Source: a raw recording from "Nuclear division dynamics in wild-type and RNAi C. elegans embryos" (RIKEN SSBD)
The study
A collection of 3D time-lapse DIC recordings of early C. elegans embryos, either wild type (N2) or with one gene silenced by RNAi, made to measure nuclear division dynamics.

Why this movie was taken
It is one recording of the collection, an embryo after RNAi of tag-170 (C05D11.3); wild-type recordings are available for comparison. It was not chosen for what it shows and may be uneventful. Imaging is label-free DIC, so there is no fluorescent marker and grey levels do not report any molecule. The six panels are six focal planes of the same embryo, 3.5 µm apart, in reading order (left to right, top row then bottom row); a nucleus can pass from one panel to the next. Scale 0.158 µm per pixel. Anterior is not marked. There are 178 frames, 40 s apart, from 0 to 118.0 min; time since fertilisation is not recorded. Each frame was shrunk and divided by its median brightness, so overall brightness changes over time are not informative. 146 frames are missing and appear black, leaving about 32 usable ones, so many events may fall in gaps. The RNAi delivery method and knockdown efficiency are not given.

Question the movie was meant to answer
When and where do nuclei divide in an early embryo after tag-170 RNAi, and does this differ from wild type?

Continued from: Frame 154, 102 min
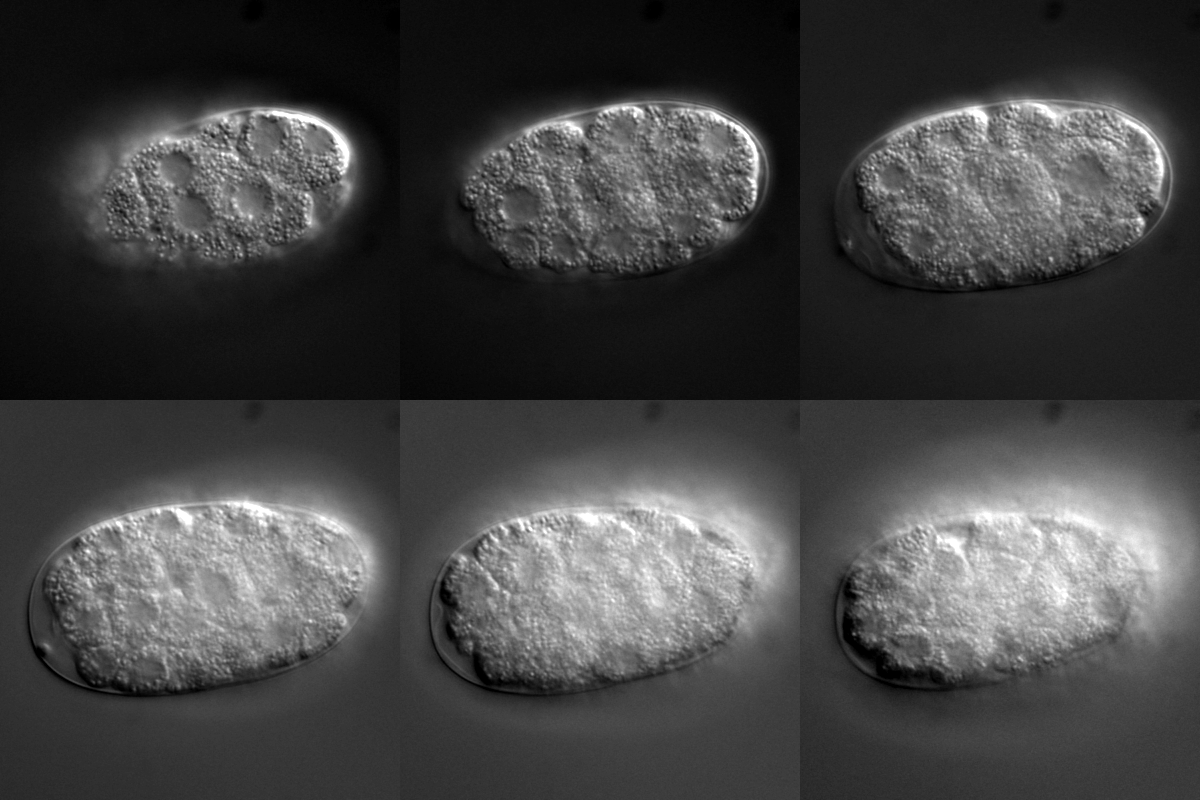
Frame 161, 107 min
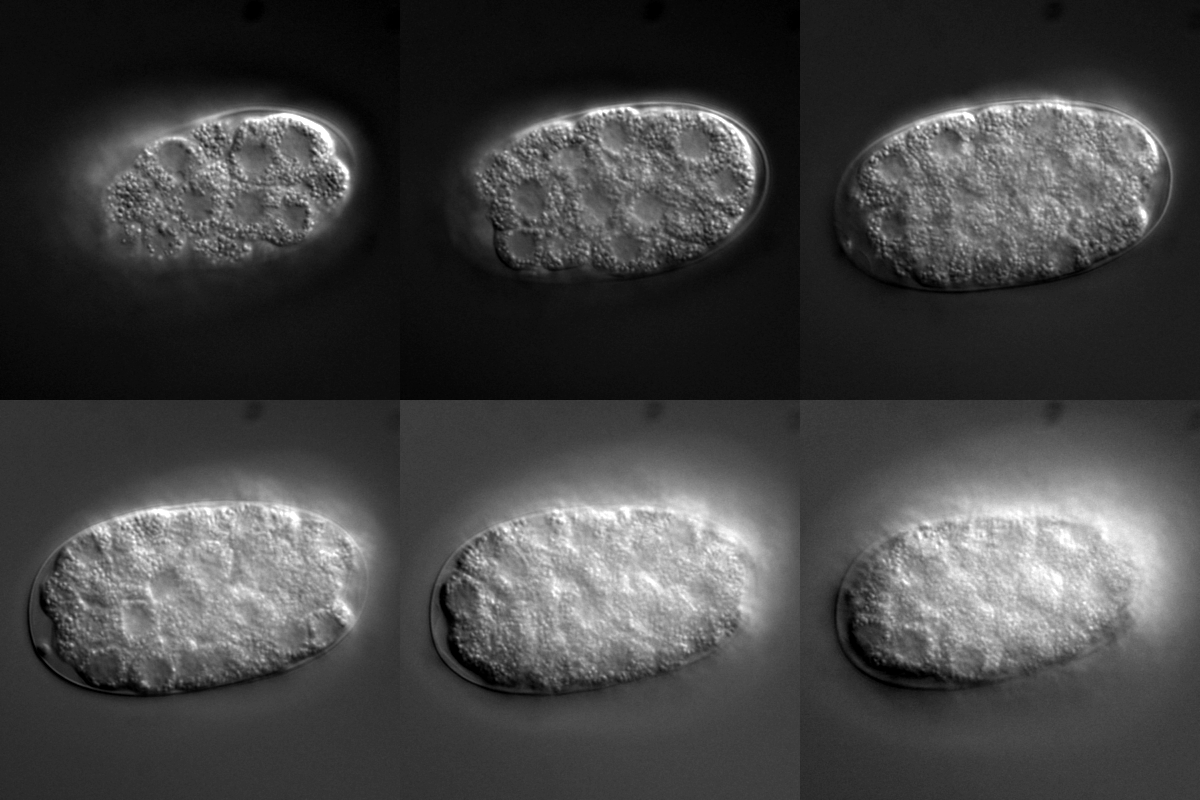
The AB descendants are leaving their fifth division round and rebuilding nuclei, while the internalising E cells have probably entered mitosis. In the second-shallowest plane, granular or vague cytoplasm has given way to several crisp, round nuclei. Two small, bulging cells at the anterior-dorsal corner, already separate at 102 min, now hold clear nuclei, as expected of recent daughters. Further nuclei have sharpened anteriorly at mid-depth. No spindles were caught, so individual sister pairs cannot be assigned.

Ep's nucleus broadened into a blurred clear zone at 105 min and is gone by 107 min, and the central nucleus assigned to Ea is lost over the same interval. That places their envelope breakdown about 40 min after their own nuclei formed, whereas the MS daughters took less than 30. In wild type Ea and Ep likewise have long cycles of 40–42 min, against 22–24 min for the MS daughters (PMC4152275). Daughter nuclei are not yet distinct, so the division itself is inferred.

The notches on the ventral flank have smoothed into a nearly continuous surface. That fits completion of covering after gastrulation movements, but relaxation after mitosis could do the same. Some large posterior nuclei persist in the shallowest plane, so the lineages remain out of step. Nothing here clearly indicates an RNAi defect.

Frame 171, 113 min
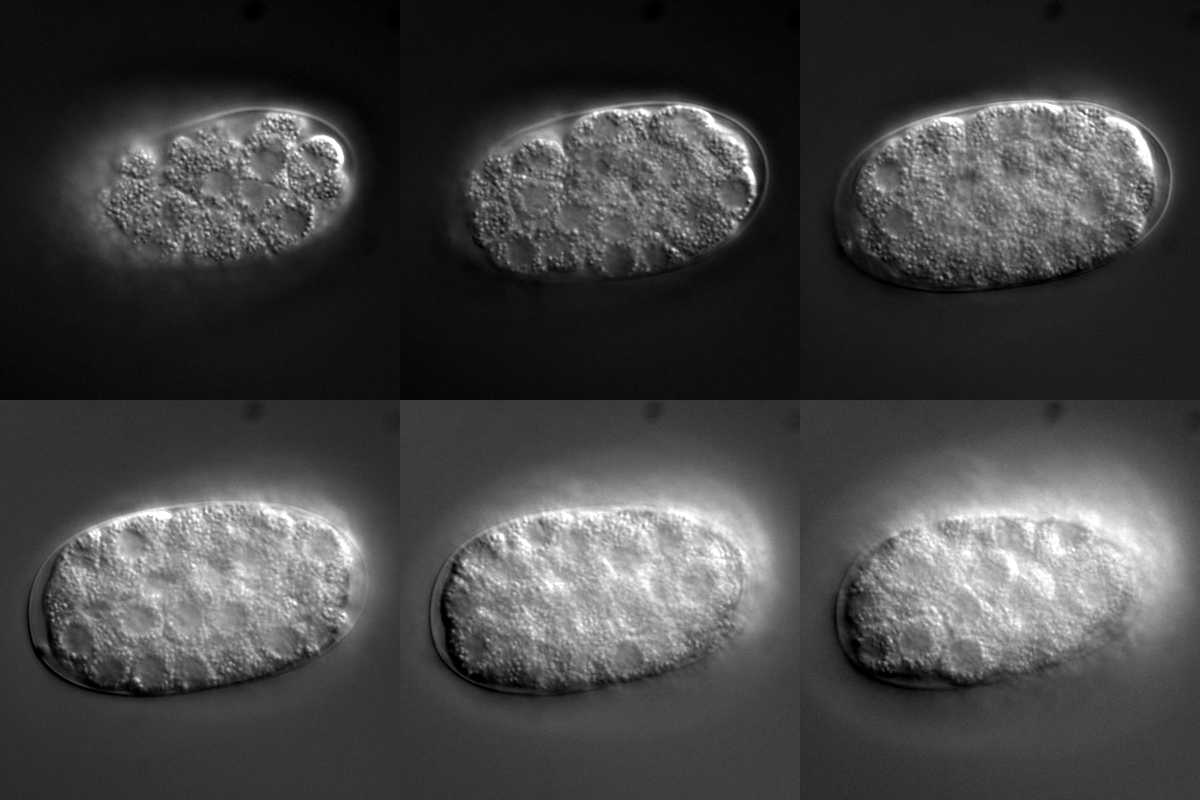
The embryo has split into two timing groups: the AB descendants have settled into interphase, while some anterior-ventral and posterior cells have probably just divided. Many round nuclei now stand out beneath the presumed dorsal flank at mid-depth and in the deepest plane, where they were fewer or vaguer, as expected when envelopes re-form and nuclei swell after mitosis.

In the second-shallowest plane, a straight membrane now separates two cells with facing clear zones, near where one large nucleus lay, so they are probably new sisters. Position and timing suit MS descendants, though an AB origin is possible. At the posterior end, one of two large, adjacent nuclei is gone, and small rounded lobes bulge there, consistent with mitosis in C or D descendants.

A new cleft beside the presumed sisters interrupts the ventral surface that had smoothed by 107 min. It lies farther anterior than the earlier cleft and adjoins rounded cells, so local rounding around division probably opened it. That makes clefts here weaker evidence for E ingression.

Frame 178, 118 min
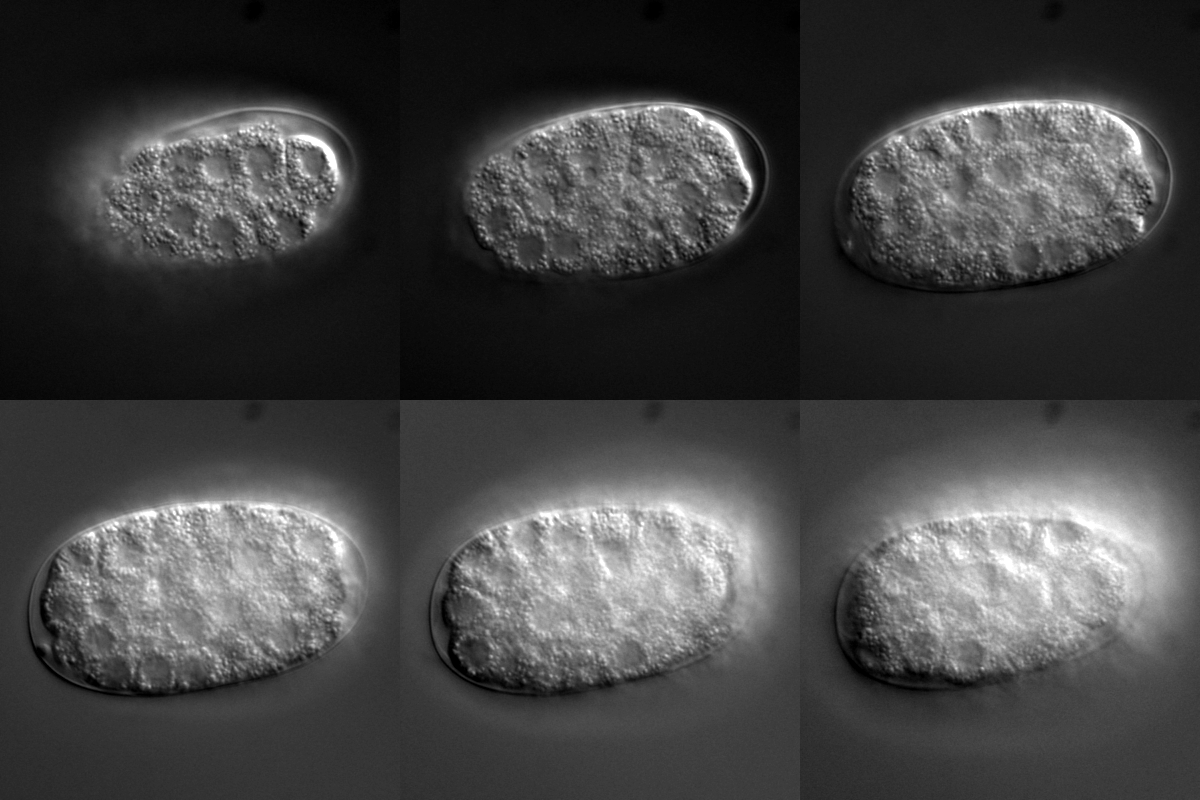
The cells that were rounded and dividing on the ventral and posterior surfaces have relaxed back into a continuous sheet, probably as cortical tension fell and adhesion spread after cytokinesis. The deep notches and separate lobes were still present at 114 min but are largely smooth by 118 min. Several round nuclei now line the shallowest plane, where granular lobes and fewer nuclei lay before, consistent with newly rebuilt interphase nuclei. At the posterior-ventral edge, a broad domed cell with a crisp nucleus and a straight boundary replaces two small bulges. It may be a spreading daughter or a neighbour that moved in. The anterior-ventral cleft closed too, supporting local rounding around division as its cause.

The posterior cells have pulled back from the shell, so compaction continues. Some deep nuclei are fainter, through renewed mitosis or a shift in depth. As the recording ends, lineage-specific timing still resembles wild type and no RNAi defect is evident, but the gaps could hide modest delays, and E internalisation is inferred from nuclear positions rather than seen at the membrane.

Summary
The early embryo divides a fixed volume inside its shell. Each lineage runs its own cell-cycle clock, while spindle forces, cortical tension and adhesion place the daughters. The pronuclei had met off-centre at 0 min and were centred and rotated by 3 min. Unsampled divisions then gave a larger AB and smaller P1 by 13 min and four cells by 25 min. AB daughters divided by 41 min, with EMS and then P2 probably following, giving about eight cells by 51 min. AB nuclei vanished nearly together at 52–54 min and had re-formed as more, smaller nuclei by 62 min, while MS and E were in or leaving mitosis. The presumed C cell lost its nucleus at 63–64 min and had divided by 71 min. The next AB round ran from about 71 to 79 min, and P3 divided at about 73–75 min. Between 80 and 92 min the Ea nucleus moved inward and a ventral cleft opened, probably marking gastrulation. A further AB round began between 92 and 102 min, and both E nuclei were lost between 102 and 107 min. By 118 min many small interphase nuclei lay beneath a smooth surface.

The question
The movie answers this partly. Nuclei divide repeatedly in a wild-type order: AB cells first, then MS and E, then C and P3, with Ea and Ep dividing late. The clearest timings are 52–54 min (AB nuclei lost), 63–65 min (C), 71–75 min (AB, then P3) and 102–107 min (Ea, Ep). The 3–13, 13–25, 32–41 and 79–92 min gaps only bracket other divisions. From centred, ragged pronuclei to loss of the four AB nuclei took 49–51 min here, against about 42, 42, 43 and 54 min in four wild-type recordings, so this embryo ran slower than three of them but within their range. The next AB interval was about 17–20 min, against 16–18 min in three. Temperature may differ between recordings, identities come from position, knockdown is unverified, and this is one embryo. A small slowing, weak RNAi or a dispensable gene all remain possible, but no change in division order or failed early division was seen.

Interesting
1. A small smooth body touches the anterior side of EMS's nucleus at 32 min. It is probably a centrosome region, but a micronucleus would mean missegregation, relevant to a gene needed for microtubule formation in touch neurons (PMC4349099). Confidence is low, from one frame. Histone and γ-tubulin markers in several embryos would distinguish them.

2. Ea and Ep keep their nuclei for about 40 min, from about 64 to 102–107 min, while the MS daughters divide in under 30 min. This resembles the wild-type E delay, which needs the P2–EMS signal and WEE-1.1 (PMC4152275), so that signalling probably still works after this RNAi. Confidence is moderate, because identities come from position and the MS division fell in a gap. Lineage tracing with an E-lineage reporter would test it. AB rounds also lengthen, from about 17–20 min to 20–30 min.

3. Ventral clefts opened and closed twice, at 92–102 and 113–118 min. The first overlies E nuclei that moved inward and is probably gastrulation; the second, beside newly rounded cells, is probably mitotic rounding. Confidence in the first is moderate. Imaging myosin and membrane with an E-lineage marker would separate apical constriction from rounding.

